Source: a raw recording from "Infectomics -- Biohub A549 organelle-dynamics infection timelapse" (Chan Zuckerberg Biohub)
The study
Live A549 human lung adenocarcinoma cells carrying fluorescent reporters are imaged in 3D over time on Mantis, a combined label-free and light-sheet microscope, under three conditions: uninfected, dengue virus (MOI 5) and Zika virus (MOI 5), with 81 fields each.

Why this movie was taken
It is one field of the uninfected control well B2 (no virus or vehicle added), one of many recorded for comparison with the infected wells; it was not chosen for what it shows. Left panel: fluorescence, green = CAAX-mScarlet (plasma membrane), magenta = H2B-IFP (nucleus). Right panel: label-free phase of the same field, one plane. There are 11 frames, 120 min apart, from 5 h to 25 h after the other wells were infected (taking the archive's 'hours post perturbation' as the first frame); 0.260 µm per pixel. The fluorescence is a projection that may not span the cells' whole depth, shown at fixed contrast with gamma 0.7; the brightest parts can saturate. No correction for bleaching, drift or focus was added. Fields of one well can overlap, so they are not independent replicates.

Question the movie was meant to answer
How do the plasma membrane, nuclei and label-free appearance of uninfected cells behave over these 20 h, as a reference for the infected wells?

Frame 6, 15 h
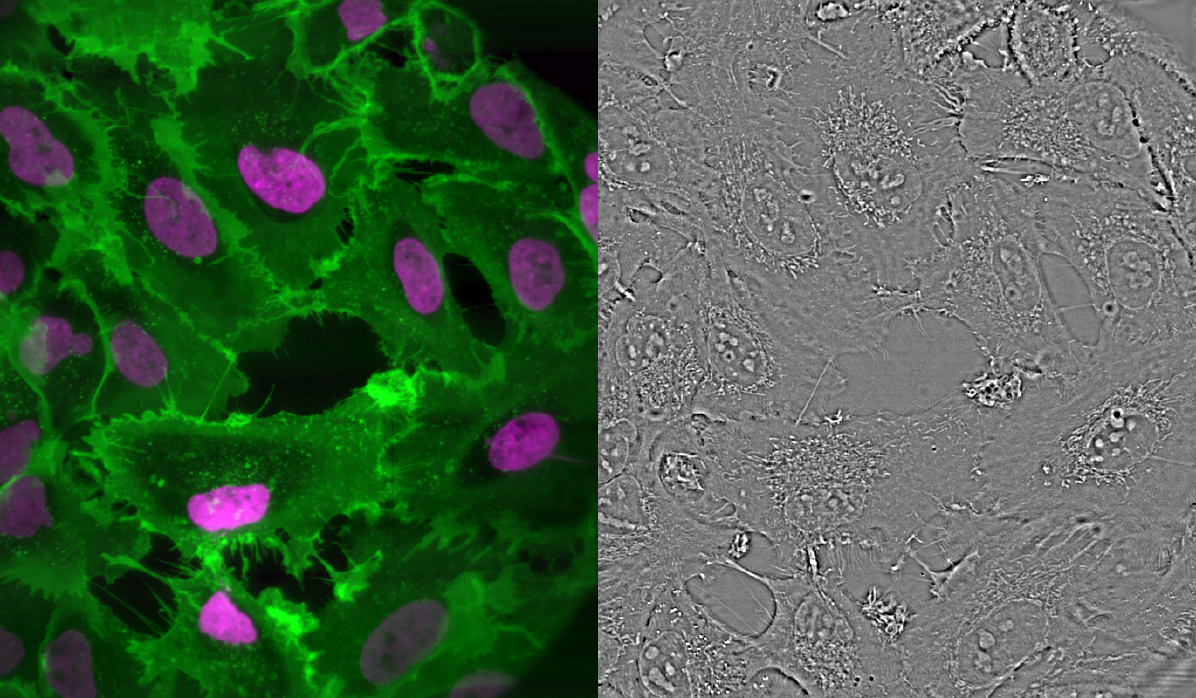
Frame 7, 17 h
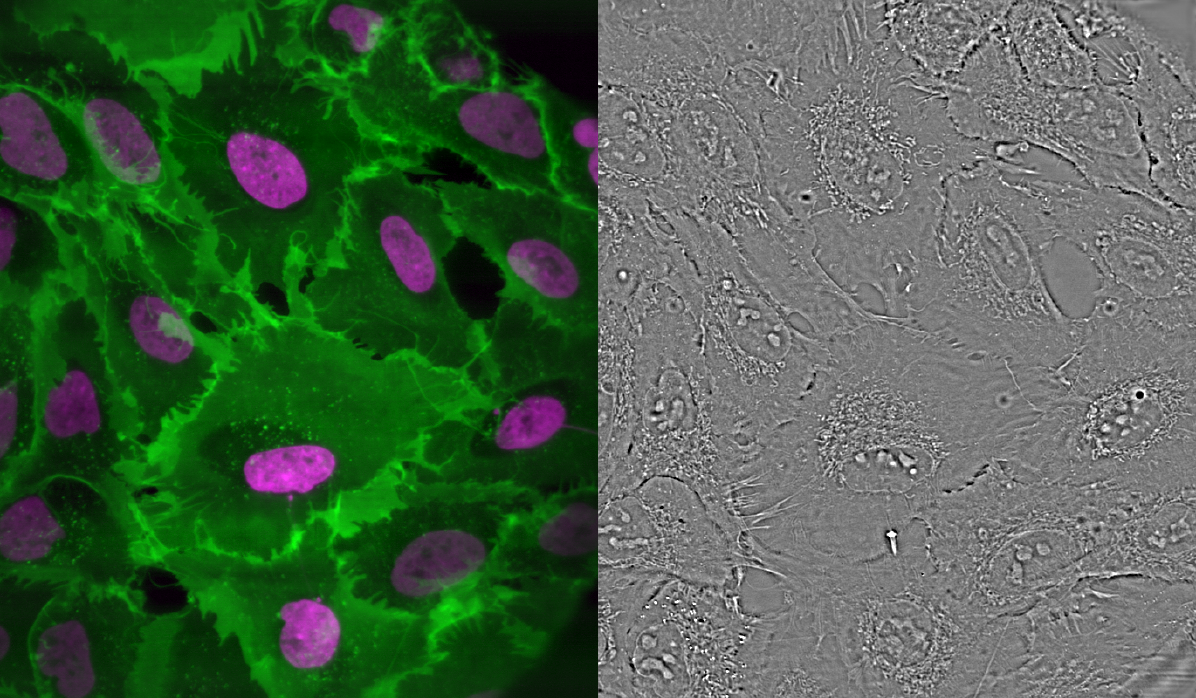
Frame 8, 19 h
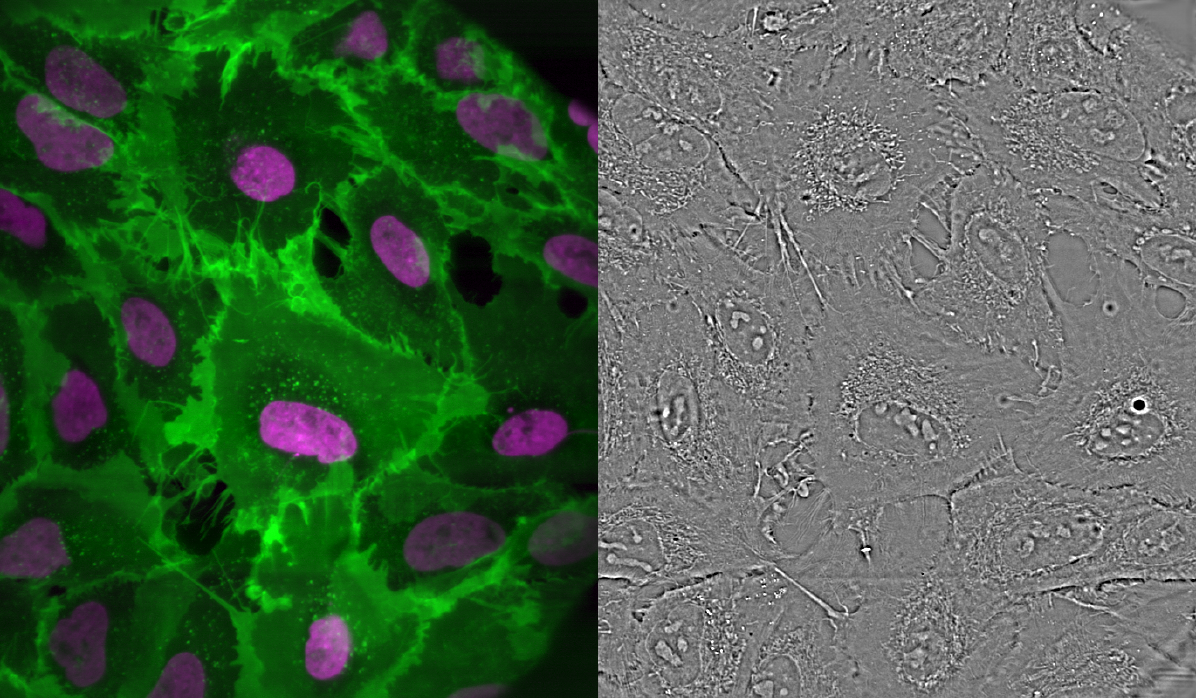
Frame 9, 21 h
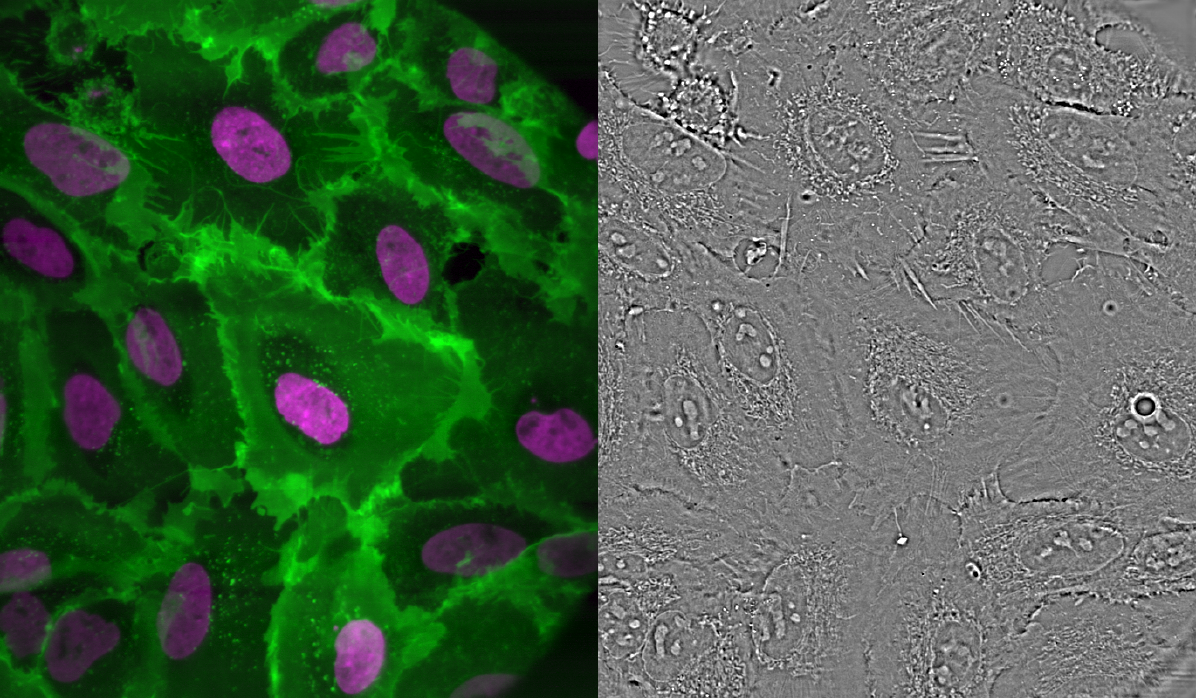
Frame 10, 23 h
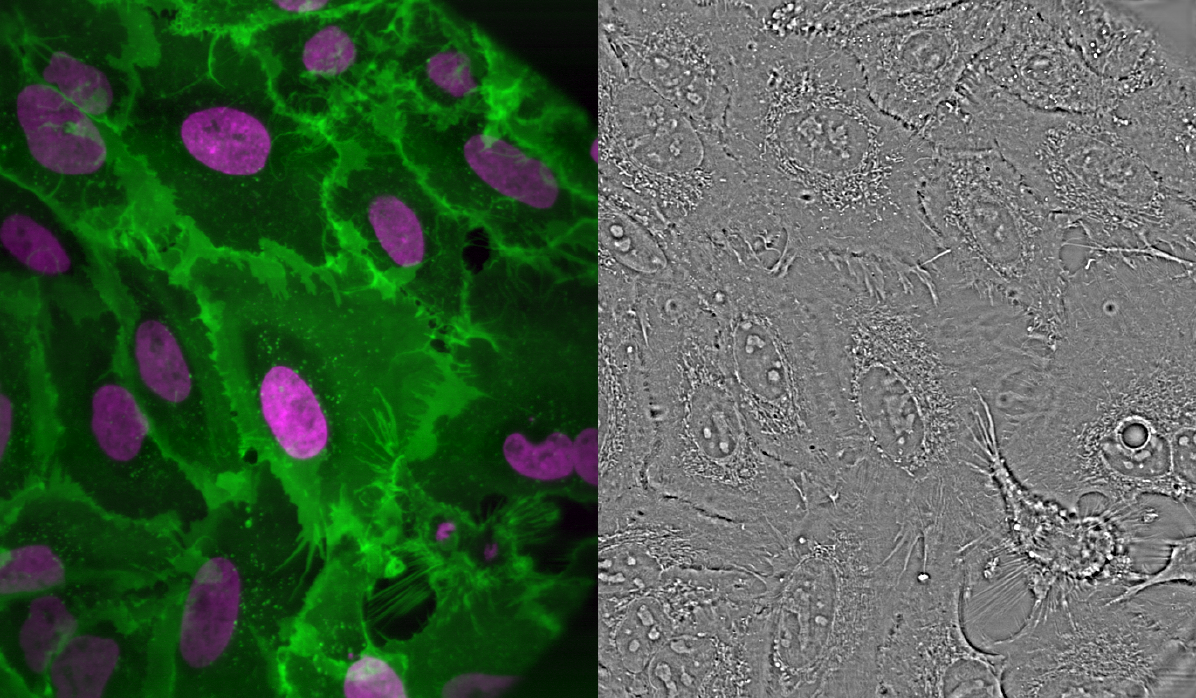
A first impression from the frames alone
A single round body swells beside a nucleus and bends it into a curved shape in an uninfected cell. Seen in frames: a phase-dark round body of about 2 µm at 15 h is about 3 µm at 19 h, 5 µm at 21 h and 9 µm at 25 h, with a ringed outline when large. The nucleus is notched at 21 h and strongly curved around the body at 23 h, and the two move together. The body carries no H2B. If it is a sphere, these diameters imply roughly a 90-fold volume increase in 10 h. Inference: a fluid-filled vacuole (macropinosome, swollen endolysosome or autolysosome) fed by fusion or osmotic inflow is more likely than loose debris. An engulfed body or lipid droplet is less likely but open. Established knowledge: large vacuoles can follow defects in endolysosomal membrane trafficking, and Zika virus has been linked to vacuolation, so a spontaneous case in a control well matters as a false-positive reference. Why only one cell does this is unexplained.

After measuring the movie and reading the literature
One vacuole swells and dents a nucleus
In one cell of an untreated lung cancer culture, a single round, apparently fluid-filled bubble beside the nucleus grew from about 2 to about 9 micrometres across in ten hours, and a notch appeared in the nucleus where the bubble lay.

What cannot be tested comes first: there is no membrane marker, fluid tracer, z-stack or perturbation here, so the body's identity and its role in bending the nucleus are inferences from one cell.

What is seen: in one cell at the right edge of this uninfected field, a dark, round body beside the nucleus grows from 1.8 µm at 15 h to 8.8 µm at 25 h; a dot at 13 h is a less certain start. A sphere of those sizes would gain volume about a hundred-fold, with wide error because the early sizes are near resolution. The H2B outline has no notch at the body until 19 h. At 21-25 h it has one, lying within about 10 pixels of the body's centre, and the nucleus ends as a crescent. Notch and body diameters agree only roughly.

Could the image processing make this? The phase image is one plane and filtered, so the ringed look and grey interior are partly optical, and absolute size carries that error. Defocus or contrast cannot put a matching notch into the separately acquired H2B channel, and phase sharpness is maintained. The fluorescence is a projection, so it cannot show whether the body lies beside, above or below the nucleus. Two-hour gaps leave identity between frames to inference.

The body is dark where nucleoli are bright, lacks H2B, and at late times dims CAAX without a rim. A fluid-filled endocytic vacuole is the best account (about 70%); swollen ER or nuclear-envelope lumen is the main rival. This nucleus also carried a chromatin thread and later touches a second nucleus, but a link is untested. Bent and lobed nuclei without such a body occur in another uninfected field, so pressing by the body is supported by place and timing only.

None of five other movies opened shows a lone large sphere like it. Cross-template tests showed the search would find it, and all 11 further hits were viewed. Dark bodies of about 2 µm are seen in uninfected and Zika fields, some gone in later frames. Cells crowded with vacuoles appear in the dengue and Zika movies, one field each, so no rates follow. The single event is a caution against reading one vacuole as infection.

No paper comes with the record. The nearest one opened shows fluid-filled vacuoles in A549 under a drug; droplets denting nuclei are also known. What is left is a single untreated case followed in time. Ten searches of titles and abstracts are not exhaustive.

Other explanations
1. Swollen ER or nuclear-envelope lumen, possibly tied to this nucleus's H2B thread or H2B speck: about 15%. For: contact with the nucleus, no CAAX rim, thread at 11-19 h. Against: the speck is present at 9 h, before the body, and stays separate; the thread leaves from a different side.
2. Engulfed, extracellular or overlying body, or a pit above the cell: about 8%. Against: dark, smooth, no H2B or CAAX content, notch develops at its position. Height is unseen.
3. Lipid droplet: about 3%. Droplets do indent nuclei, but should be bright in phase; the sign is inferred from bright nucleoli.
4. Different bodies joined across frames: about 3% for 15-25 h; clearly higher for the 13 h dot.
5. Defocus of a fixed-size bead: about 1%. Against: H2B notch in another channel, sharpness maintained.
Separate from identity: the nucleus bends for another reason and the body fills the space, about 15%.

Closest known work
Nearest opened: PMC9267113 (passages read). A549 cells form macropinosome-like, Lucifer-yellow-filled vacuoles within 4 h of Jaspine B. Same: cell line, round fluid vacuoles. Differs: drug-induced and identified with a tracer. Left as new: only the followed growth of one vacuole, without drug, with a notch in the adjacent nucleus, in one cell.
PMC4329815 (passages read): review; nascent macropinosomes coalesce into large phase-lucent vacuoles gaining Rab7 and LAMP1. Differs: Ras- or drug-stimulated, many per cell, lethal.
PMC6150535 (passages read): PIKfyve inhibition gives progressively enlarging perinuclear vacuoles; near zero in untreated HEK293. Differs: drug, multiple.
PMC10120019 (passages read): lipid droplets indent hepatocyte nuclei with 1-5 µm radii. Same: inclusion dents nucleus at this scale. Differs: lipid, oleate-treated.
PMC7508361 (passages read): Zika vacuolization in myoblasts. It cites Monel 2017 (PMC5470047), which I could not open.
PMC9630563 (abstract only): large macropinosome vacuoles fragment as they mature in immune cells.

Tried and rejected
The first H2B notch fit chose wrong contours through a selection bug; replaced in a check, where the 15 and 19 h fits are near-straight lines. The concavity depth from a check (1.07, 0.52, 2.10, 1.30, 3.12, 4.16 µm at 15-25 h) is not monotonic; the 2.10 at 19 h does not match the fitted outline near the body, and the depth was not used as evidence. The first large-body search (score >=0.6) was too strict to test absence, since cross-template scores fall to 0.57; replaced in a check. The automatic solidity count found 63 of 626 nucleus-frames below 0.90 in six movies, 23 of them in the Zika movie; many viewed low values are merged or partly segmented nuclei, so it gives no clean rate of notched nuclei. The small template mostly hits a fixed optical spot at (197,208), so 2 µm bodies were not counted as rates.

